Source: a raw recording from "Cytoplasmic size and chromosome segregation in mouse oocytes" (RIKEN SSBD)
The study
The authors make the cytoplasm of mouse oocytes smaller (about half) or larger (about double), film controls alongside, and ask whether cytoplasmic size affects the spindle and chromosome segregation in meiosis I.

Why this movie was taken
It is one of many recordings collected to compare oocytes of different cytoplasmic size. Whether this oocyte is halved, doubled or control was not recorded, and the meaning of "L13" is unknown. Left panel: confocal fluorescence, a maximum projection of 11 planes 4 µm apart, so depth is lost. Markers are not named in the archive: green (EGFP channel) is probably spindle microtubules and magenta (mCherry channel) probably chromosomes, both inferred. Right panel: transmitted light, middle plane only. Field 53 µm, 0.119 µm per pixel. 160 frames, about 5.17 min apart, 0 to 821.8 min; the stage at time 0 is not recorded. 42 frames are missing and black. Jumps of the whole field are probably the microscope re-centring. Images are smoothed, with gamma 0.8 and one fixed contrast per channel; a weak channel may show mostly background, and bleaching is uncorrected. It was not chosen for what it shows and may be uneventful.

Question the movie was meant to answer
How do the green and magenta signals change in shape, arrangement and position over time, and does the cell divide during the recording?

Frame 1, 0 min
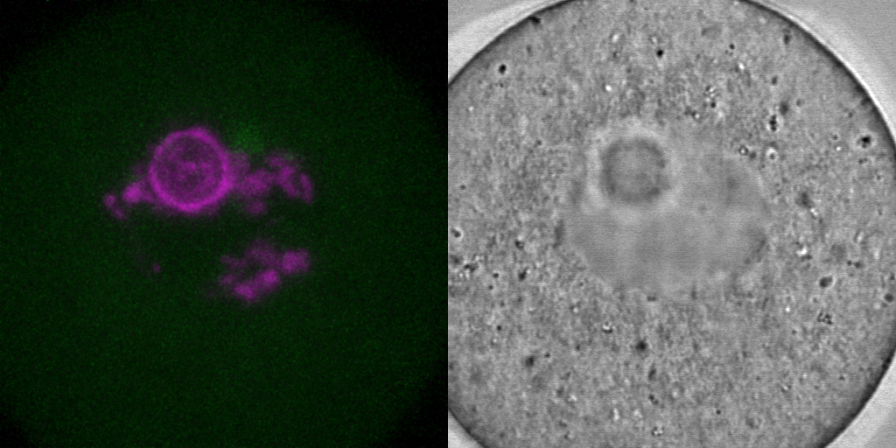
This is a mouse oocyte, a large cell that waits in prophase of meiosis I with its paired homologous chromosomes inside a nucleus called the germinal vesicle. When Cdk1 activity rises, the nuclear envelope breaks down and the chromosomes condense. Microtubules then grow from many acentriolar organizing centres and around the chromosomes, building a spindle without centrosomes. The spindle normally aligns the bivalents, moves to the cortex and segregates homologues into the egg and a small polar body. The experiment asks whether cytoplasmic volume alters this, perhaps by changing the supply of spindle components or diluting nuclear factors.

The oocyte is still at, or very near, the germinal vesicle stage: a granule-free nucleus about 24 µm across holds a dense nucleolus. Chromatin (inferred marker) wraps the nucleolus in a continuous rim, the surrounded-nucleolus state that other work links to transcriptional silence and meiotic competence, while the rest lies in clumps. The presumed microtubule reporter is mostly diffuse and looks dimmer over the nucleus, suggesting the envelope still excludes it. One faint patch beside the nucleolus may be an organizing centre. No spindle has formed. The oocyte measures roughly 60 µm across, smaller than a typical full-grown oocyte, which would fit a halved cell but cannot establish it.

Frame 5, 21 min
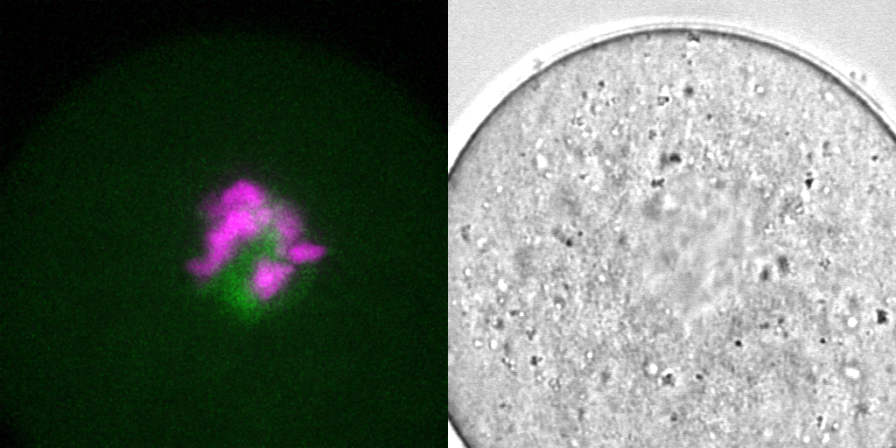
The oocyte has resumed meiosis. Its germinal vesicle broke down within the first 5 min: the nuclear boundary and nucleolus disappear, leaving only an ill-defined granule-poor zone. The nucleolus has disassembled, and its chromatin shell collapses into a compact mass. Cdk1 probably drives both, with condensin compacting the chromatin, which fits its brightening. Over the following frames the scattered clumps gather, and the chromosomes' spread shrinks from about 24 to 16 µm. Shrinkage of the nuclear remnant, actin or early microtubules could pull them in; these images cannot separate those causes.

The presumed microtubule signal beside the former nucleolus persists at 5 and 10 min, supporting an organizing centre there, while a second weak patch appears in the hollow between chromosomes. By 21 min a larger, brighter cloud fills that hollow and extends past the opposite side. Microtubules are probably assembling there, perhaps aided by chromosome-generated Ran-GTP, known to promote assembly in other work. No bipolar spindle is visible yet.

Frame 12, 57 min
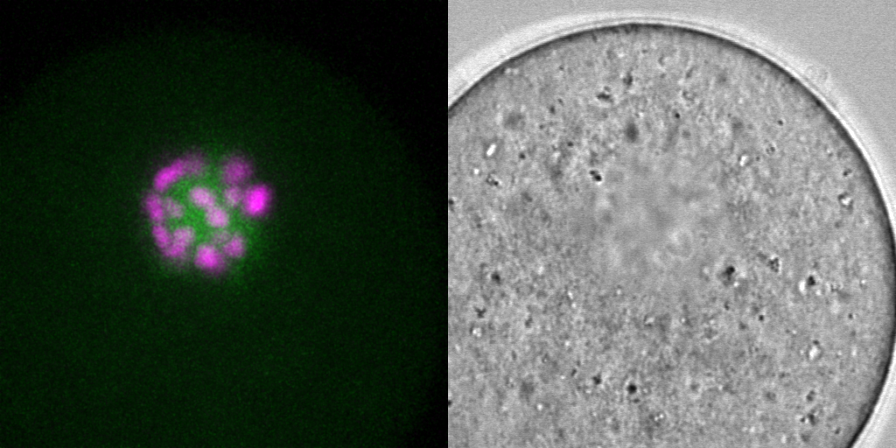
The oocyte has entered prometaphase: its chromatin has resolved into individual chromosomes, and the presumed microtubules now form a ball among them. The fused mass persists at 26 min, becomes lobed by 31 min, and by 36 min has split into lumps arranged around a central microtubule cloud. By 52 min distinct, rounded bodies are spaced apart, most in a ring about 15 µm across with two over its middle. About a dozen can be distinguished, fewer than the 20 bivalents expected, because some overlap in the projection. The overall spread barely changes, so the chromosomes have redistributed rather than dispersed.

The microtubule signal shifts from an off-centre cloud, with a second patch visible at 31 min, to the space between the chromosomes. In other mouse oocytes, growing microtubules push chromosomes to the surface of such a ball. That probably happened here too, with continued condensation helping to separate them; the cloud is already central while the lumps part, which fits this order. Only the last step, from lumps to single bodies between 36 and 52 min, falls in missing frames. No poles or metaphase plate are visible, and the ring persists at 57 min.

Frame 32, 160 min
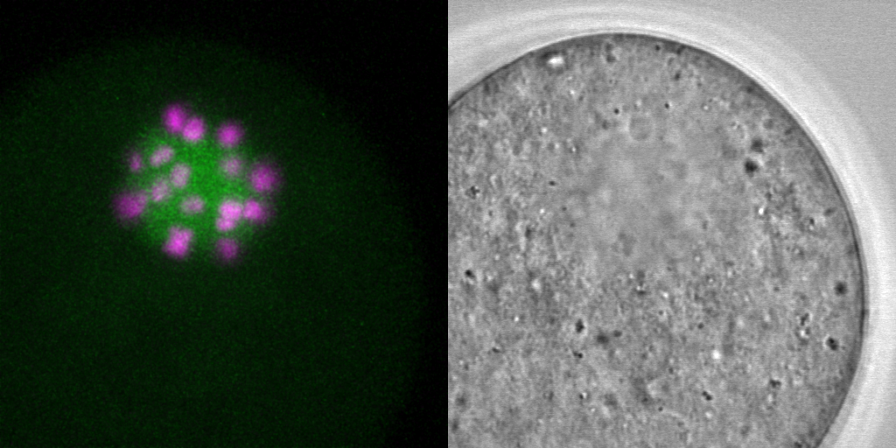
The oocyte remains in early prometaphase, having enlarged its presumed microtubule ball and spaced its chromosomes apart without yet forming two poles. Nearly all of this growth is over within half an hour: by about 88 min the chromosomes' spread has risen from 15 to 18–20 µm and the ball's projected area from about 140 to 200 µm², and both then hold steady to 160 min. The signal between chromosomes rises only slightly, by about 67 min, so microtubules are probably added mainly by enlarging the ball. About 16 bodies can now be distinguished, some two-lobed; these may be bivalents seen from the side or overlapping neighbours. Many lie at the ball's rim and others over its face, which supports the earlier idea that microtubule growth carries them to its surface, probably with help from chromosome-bound motors.

No metaphase plate is visible. Slow bipolarisation is typical of mouse meiosis I (PMC7253481), but two other oocytes of this dataset had already drawn their assemblies out to about 30 µm within roughly 1–1.5 h of nuclear breakdown, whereas this one is still round after 2.5 h. It may be slower, or seen partly end-on.

The ball's centre also drifts from about 23 to 18 µm from the nearest visible cortex. Actin-dependent movement could contribute, but oocyte rotation could alter this projected distance.

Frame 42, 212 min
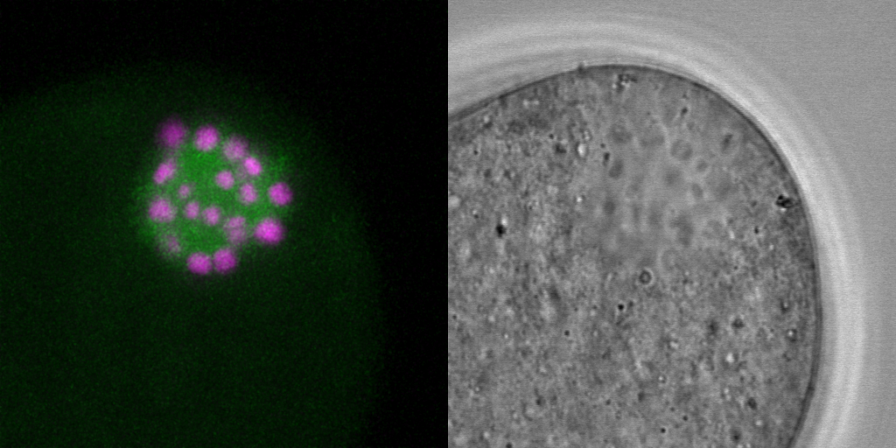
The oocyte is probably starting to give its round microtubule mass an axis, although a stable bipolar spindle is not yet clear. By 176 min the chromosomes have largely cleared the middle and form a rough ring. At 186 min the presumed microtubules extend about 4–5 µm beyond the chromosomes on two opposite sides, while crowded chromosomes mark the other two. This suggests an elongating spindle encircled by a tilted chromosome belt, the prometaphase arrangement described in other mouse oocytes. There, kinesin-5 drives microtubules apart while organizing centres sort toward the poles.

Microtubules still overhang both sides at 196 min, but by 212 min the mass looks rounder and about 17 chromosome bodies lie around its rim and across its face. The axis may have turned toward the viewer, or early bipolarity may be unstable; the projection cannot distinguish these. No metaphase plate or homologue separation is visible.

The assembly's centre is now about 14 µm from the nearest visible cortex, down from 18 µm. This strengthens the case for migration, though rotation remains possible.

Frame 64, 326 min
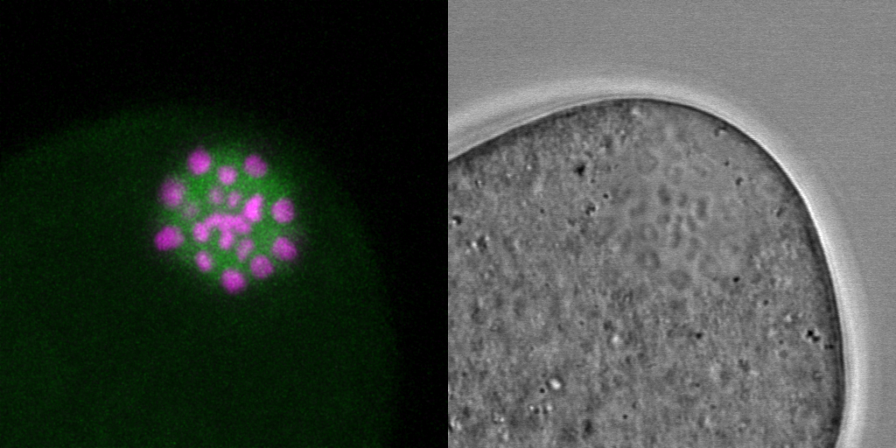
The oocyte is probably turning its prometaphase ring of chromosomes into a filled plate, seen nearly end-on. Microtubules briefly overhang two opposite sides again at 233 min, supporting an intermittently visible spindle axis. By 248 min the assembly is round, with many chromosomes at the rim and one bright elongated body, perhaps two overlapping, near the middle. From 289 to 326 min several chromosomes crowd into a central chain inside an outer ring of about nine. In other mouse oocytes, chromosomes leave the belt for the spindle interior as kinetochore attachments stabilise, which could explain this inward shift. The middle-plane transmitted image shows both central and peripheral bodies, which favours a disc, but chromosomes above and below a rounder spindle could project similarly.

About 18–20 bodies can now be distinguished, close to the expected 20 bivalents, with no sign of homologue separation or a polar body. The assembly's centre lies about 13 µm from the cortex, so any migration has slowed or runs out of plane.

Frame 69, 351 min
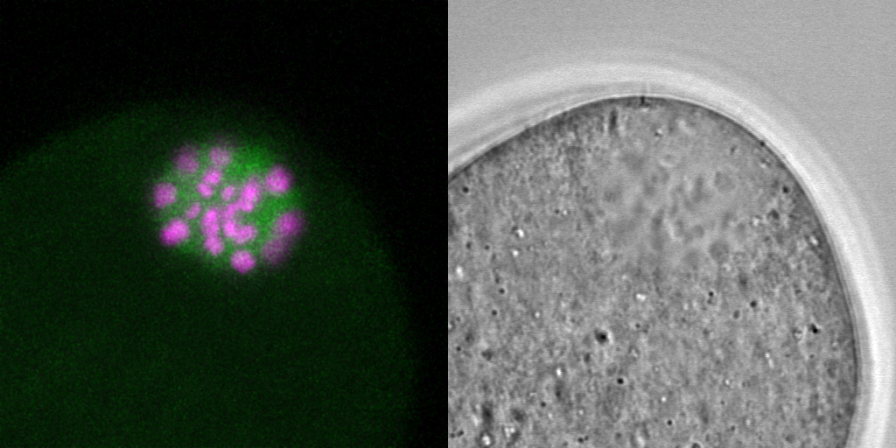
The oocyte keeps rearranging its bivalents within an otherwise stable spindle, so it has probably not settled into a tight metaphase plate. The central chromosome chain persists through 341 min while shortening and crowding into a slanting cluster. By 351 min it has opened into several short groups, while an outer ring of about eight or nine bodies remains. In other mouse oocytes, kinetochore attachments are repeatedly made and corrected for hours, partly through Aurora kinases, and chromosomes oscillate meanwhile. That could explain these local moves, but tilt of the spindle would also change which bodies overlap.

Tilt probably contributes: several rim chromosomes dim in turn, and the array, slightly oval at about 18 by 16 µm from 326 to 341 min, narrows to about 19 by 14 µm at 351 min. The presumed microtubules are about 30% brighter around the chromosomes' cortex-facing side than on the far side at 351 min, but they were equally lopsided at 326 min, so this is not a new bias and no pole is resolved there. A spindle leaning slightly out of end-on would expose more microtubules on one side. Homologues have not separated, and the spindle remains about 12–13 µm from the cortex, showing no renewed migration.

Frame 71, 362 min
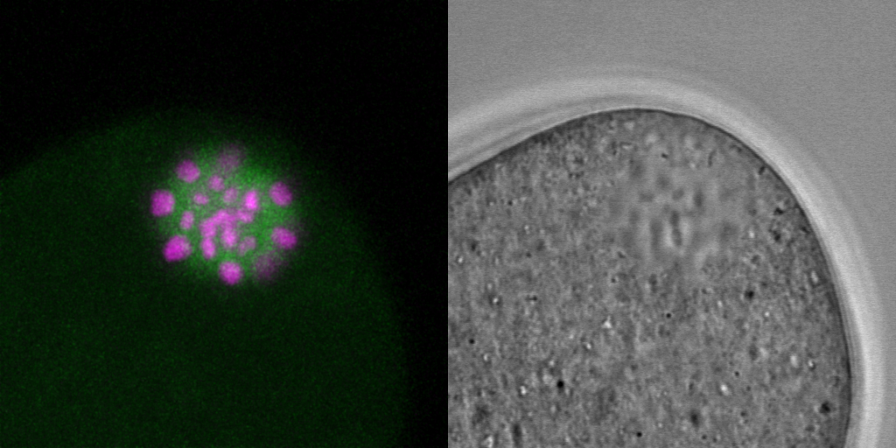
The spindle appears to have returned toward a nearly end-on view, with its bivalents in a concentric rosette: about eight larger, rounder bodies on the rim enclose about eleven smaller ones. In other dividing cells, metaphase plates viewed this way often carry small chromosomes inside and large ones outside. Inner bivalents stretched along the viewing axis would also look small, so the pattern favours a plate or thick disc without proving one.

The array widens again from about 14 to 16 µm across its narrow side by 362 min while its long side stays at 18–19 µm, so the narrowing at 351 min was a small, passing tilt on a disc that is always seen slightly oblique. Two rim chromosomes remain dim or change brightness between frames, probably because they fall between the widely spaced focal planes. The inner groups still shift locally, consistent with continuing attachment adjustment.

The presumed microtubules still lean toward the cortex-facing side, though less at 362 min than at 351 or 357 min, as expected if the same slight tilt exposes one half of the spindle. The spindle stays about 12 µm from the cortex, and homologues have not visibly separated.

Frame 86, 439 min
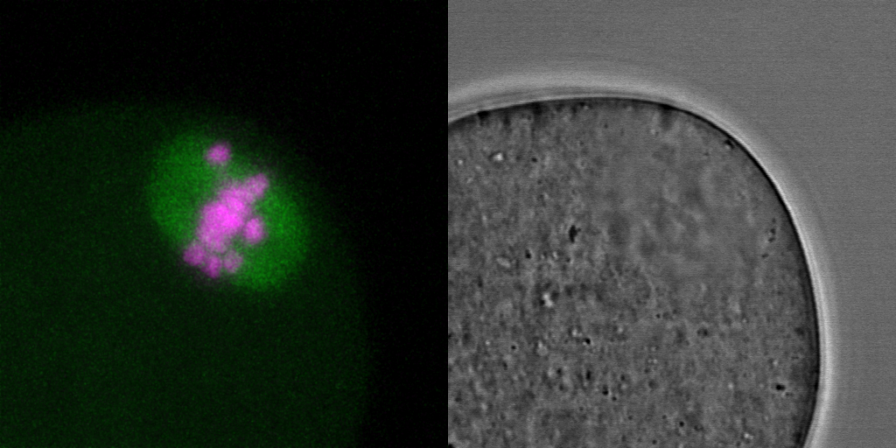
The oocyte now has a clear bipolar spindle, turned nearly side-on, with most bivalents gathered at its equator. The rosette persists at 388 min. From 408 to 419 min its inner bivalents crowd into one dense clump within a ring of about six to eight separate rim bodies, while the presumed microtubules begin to overhang two opposite sides. By 439 min they form a broad-ended barrel about 24 by 15 µm, and most chromosomes lie in an irregular band across its middle. A disc of chromosomes swinging from pole-on to side-on would pass through this sequence, which supports the earlier reading of the rosette as a plate or thick disc. Real crowding of bivalents toward the equator over the same half hour could add to it. Turning exposes length previously hidden along the viewing axis, so elongation cannot be measured; whether the spindle or the whole oocyte rotated is also unclear.

The plate remains loose. One body lies roughly 6 µm from the band's midline toward one pole, probably a bivalent still lacking stable attachment to both poles; in other oocytes such chromosomes often align late. Homologues have not separated. The spindle's visible axis runs roughly parallel to the nearest cortex, about 11 µm from its centre, so neither pole is yet directed at it.

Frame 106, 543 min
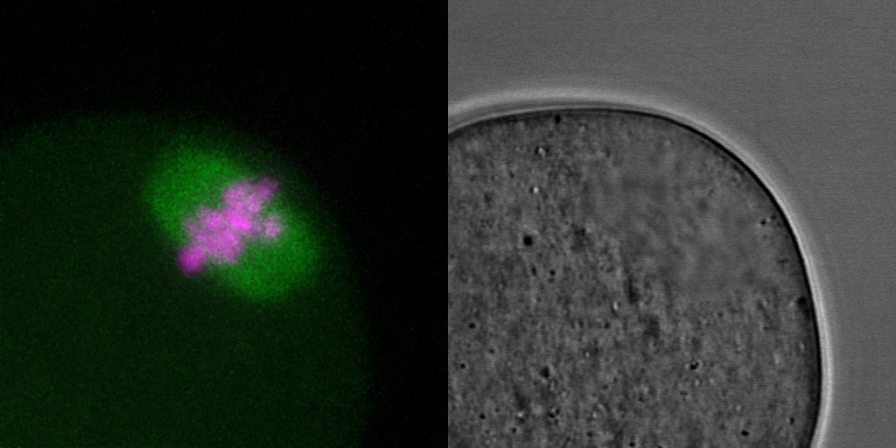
The oocyte holds its bipolar spindle but has not stably aligned its bivalents, and homologues remain together about 9 h after nuclear breakdown. By 455 min most chromosomes have tightened into a band about 5 µm thick, and nothing stands far off it. From 465 to 543 min, however, every visible frame shows one or two bodies displaced toward the pole opposite the earlier outlier. Their outer edge reaches about 5–7 µm from the band's midline, farthest at 486–491 and 527 min. Only at about 476–481 min does a body also stand off on the first side. By 543 min the displaced body is fainter and nearer the plate, which has become broader and ragged.

Missing frames and crowding hide identities, but this persistent one-sidedness suggests one or a few bivalents that repeatedly start toward the equator without staying there, rather than chromosomes alternating between poles. Repeated loss and correction of kinetochore attachments would explain it. In half-volume mouse oocytes a single bivalent can keep the spindle checkpoint active (PMC3220673), so these may be delaying anaphase, though that is not measured here.

The presumed microtubule barrel lengthens slightly, from about 24 to 26 µm, through growth or reduced tilt, and its ends stay broad. It remains parallel to the cortex and about 11 µm away, so neither renewed migration nor polar-body formation is visible.

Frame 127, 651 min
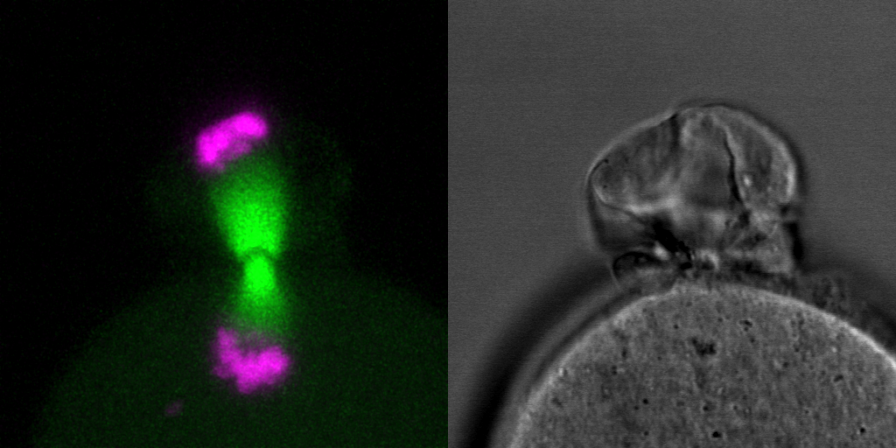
The oocyte has segregated its homologues and is extruding the first polar body, about 10 h after nuclear breakdown. From 553 to 584 min no bivalent stands off, and the plate is a bumpy but gathered band 5–6 µm thick. By 594 min two loose groups of individual chromosomes lie about 10 µm apart, so anaphase began within the preceding 10 min, probably once APC/C activation let separase cleave arm cohesin.

The spindle still lies parallel to the cortex, which is already notched over its middle. At 605 min two bulges flank this cleft and the sets, now compact, are 19 µm apart. The spindle then turns upright relative to the oocyte, almost fully by 631 min, and one set passes into the protrusion. In other mouse oocytes, spindles parallel to the cortex furrow it early and divide very unequally only if one pole anchors there and is driven outward, probably by actin (PMC6168559); that probably happened here.

The presumed microtubules brighten sharply between the sets from 605 min, consistent with bundling into a central spindle, whose elongation probably helps widen the separation to 26 µm by 651 min. The bundle pinches from about 7 to 3–4 µm, probably under an actomyosin ring. A dark arc crosses it, resembling a midbody where packed proteins exclude the reporter. The two cells remain linked, so abscission is not shown.

A faint body in the chromosome channel, first seen at 605 min well to the side of the spindle, lies about 11 µm from the oocyte's set at 651 min: possibly a lost chromosome, but equally a non-chromosomal aggregate.

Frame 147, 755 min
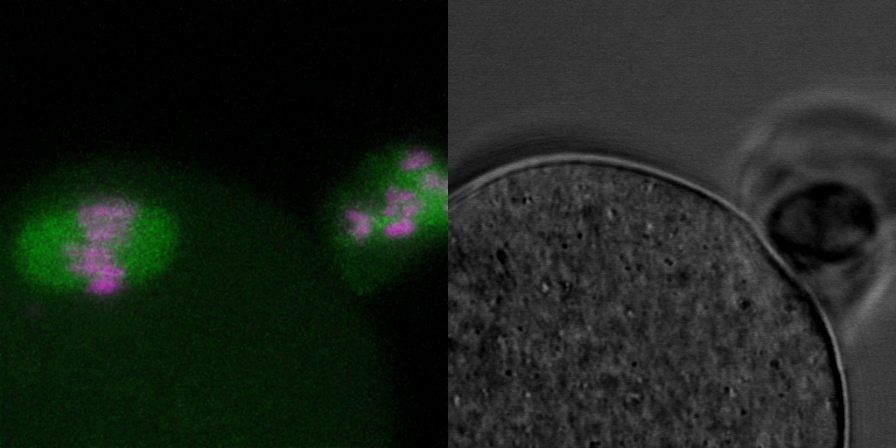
The oocyte has gone straight from meiosis I into meiosis II, rebuilding a bipolar spindle without forming a visible nucleus. At 667 min the sets are about 28 µm apart and the microtubule bundle has narrowed to about 2.5 µm. By 682 min only a thread remains and the sets lie about 22 µm apart, as if the central spindle no longer holds them; by 698 min no bundle joins the cells, though abscission is unresolved. The oocyte's set has already opened into separate condensed chromosomes, presumably sister pairs, around a microtubule mass at 682 min; the polar body's opens only by 703 min. Returning Cdk1 activity and Mos–MAPK signalling probably prevent nuclear re-formation and DNA replication.

The oocyte's array is already oval, about 16 by 12 µm, at 703–724 min with its chromosomes spread across it. It lengthens steadily to about 19 by 12 µm at 755 min, roughly parallel to the nearest cortex, with most chromosomes in a central band. This took far less time than in meiosis I, matching the faster bipolarisation described for meiosis II (PMC7253481), although tilt affects its apparent length. Metaphase II arrest is expected but unproven.

The polar body also assembles microtubules. It stretches to about 25 µm by 713 min and constricts into two lobes by 718–724 min, still joined by a microtubule bridge. The far lobe carries only a few chromosome bodies, and others trail through the neck at 729–739 min. So unequal a partition resembles fragmentation or deformation more than an orderly second division, but does not exclude one.

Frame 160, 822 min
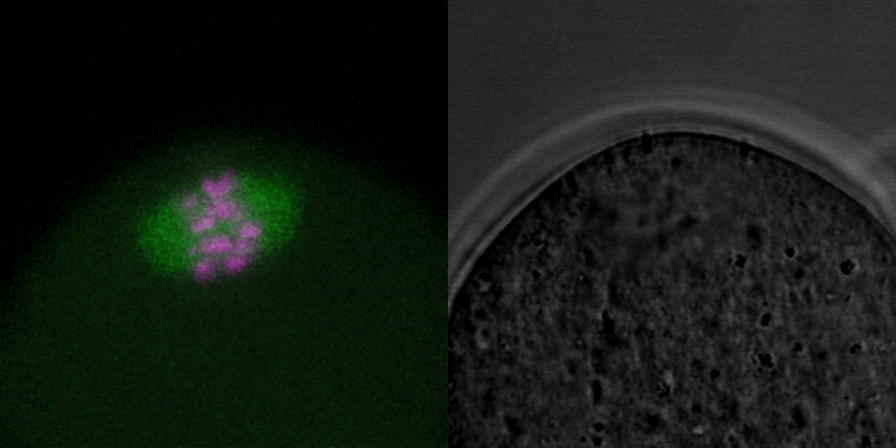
The oocyte keeps its meiosis II spindle to the end of the recording, about 20 by 12 µm and still roughly parallel to the cortex, about 10–11 µm away. This fits approach to, or arrest at, metaphase II, where in other oocytes Emi2 holds APC/C inactive until fertilisation, but no arrest marker is imaged.

Most chromosomes form a band about 6 µm thick at 786 min, with one bulging toward a pole. The array then opens to about 9 µm at 811 min and 10 µm at 822 min, with individual bodies resolved and a gap near its middle. A disc-like plate tilting toward the viewer could produce this with little change in spindle length, but loosening alignment remains possible. The chromosomes do not form two sets, so anaphase II is not visible.

At 765 min the polar body still carries several separated chromosome groups among microtubules; it then leaves view, so its fate is unknown. The movie therefore shows one asymmetric division and no second division of the oocyte.

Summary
A mouse oocyte builds its meiotic spindle without centrosomes, then divides asymmetrically, keeping most cytoplasm for the egg. This oocyte begins with a germinal vesicle, which breaks down within 5 min. Chromatin collapses into a mass and resolves into individual chromosomes by 52 min. The presumed microtubules grow among them into a ball that enlarges until about 88 min, probably pushing chromosomes to its surface with motor help. An axis appears intermittently from about 181 min; a ring, then a rosette, of bivalents follows (212–388 min). By 439 min a barrel spindle lies side-on, with bivalents standing off its plate until about 548 min, probably reflecting unstable kinetochore attachments. Between 584 and 594 min the homologues begin to separate, probably after APC/C activation, while the spindle still lies parallel to the cortex. The spindle then turns upright by 631 min and one set enters a polar body. A microtubule bundle joins the cells, thins, and is gone by 698 min. Without forming a visible nucleus, the oocyte builds a second spindle by 755 min and keeps it to 822 min, consistent with approaching metaphase II arrest.

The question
The movie answers the question clearly for the overall sequence and for division, but partly for mechanism. The chromosome signal passes from nucleolar rim and clumps (0 min) to scattered bodies (160 min), rosette (351–362 min), band (439–584 min) and two sets (594–651 min). The microtubule signal passes from diffuse to ball, barrel and central bundle. A second spindle then forms (703–822 min). The assembly moves from about 23 to 11–12 µm from the visible cortex, but rotation could contribute. The oocyte divides once, by polar-body extrusion; anaphase onset is fixed to within 10 min, but abscission is not resolved. One oocyte of unrecorded size cannot test the effect of cytoplasmic volume.

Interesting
First, bivalents stood off the plate, mostly toward one pole, from 465 to about 548 min, and anaphase followed only after the last had rejoined, at least 30 min earlier. This would fit a checkpoint that waits for stray bivalents: a single bivalent can sustain it in half-volume oocytes (PMC3220673), although others report that meiosis I proceeds despite rare misaligned bivalents (PMC3898714). I am confident of the order but not of the cause. Tracking labelled kinetochores in 3D alongside Mad2 and a securin reporter would test it.

Second, anaphase began with the spindle parallel to the cortex; the nearby cortex was notched over its middle at 594 min, and only afterwards did the spindle turn, between 605 and 631 min. In other oocytes such spindles risk a nearly equal division unless one pole anchors and protrudes (PMC6168559). I am confident of the sequence in projection; what turned the spindle is a guess. Imaging actin and the membrane in 3D would show whether one pole is captured and driven outward.

Third, the polar body assembled microtubules and split into two unequal, still connected lobes with unequal chromosome groups (703–765 min), so it may retain M-phase activity. I am confident of the rearrangement but not of its meaning: fragmentation, deformation or an attempted second division could explain it. Longer imaging with membrane, kinetochore and Cdk1-activity reporters would distinguish these.

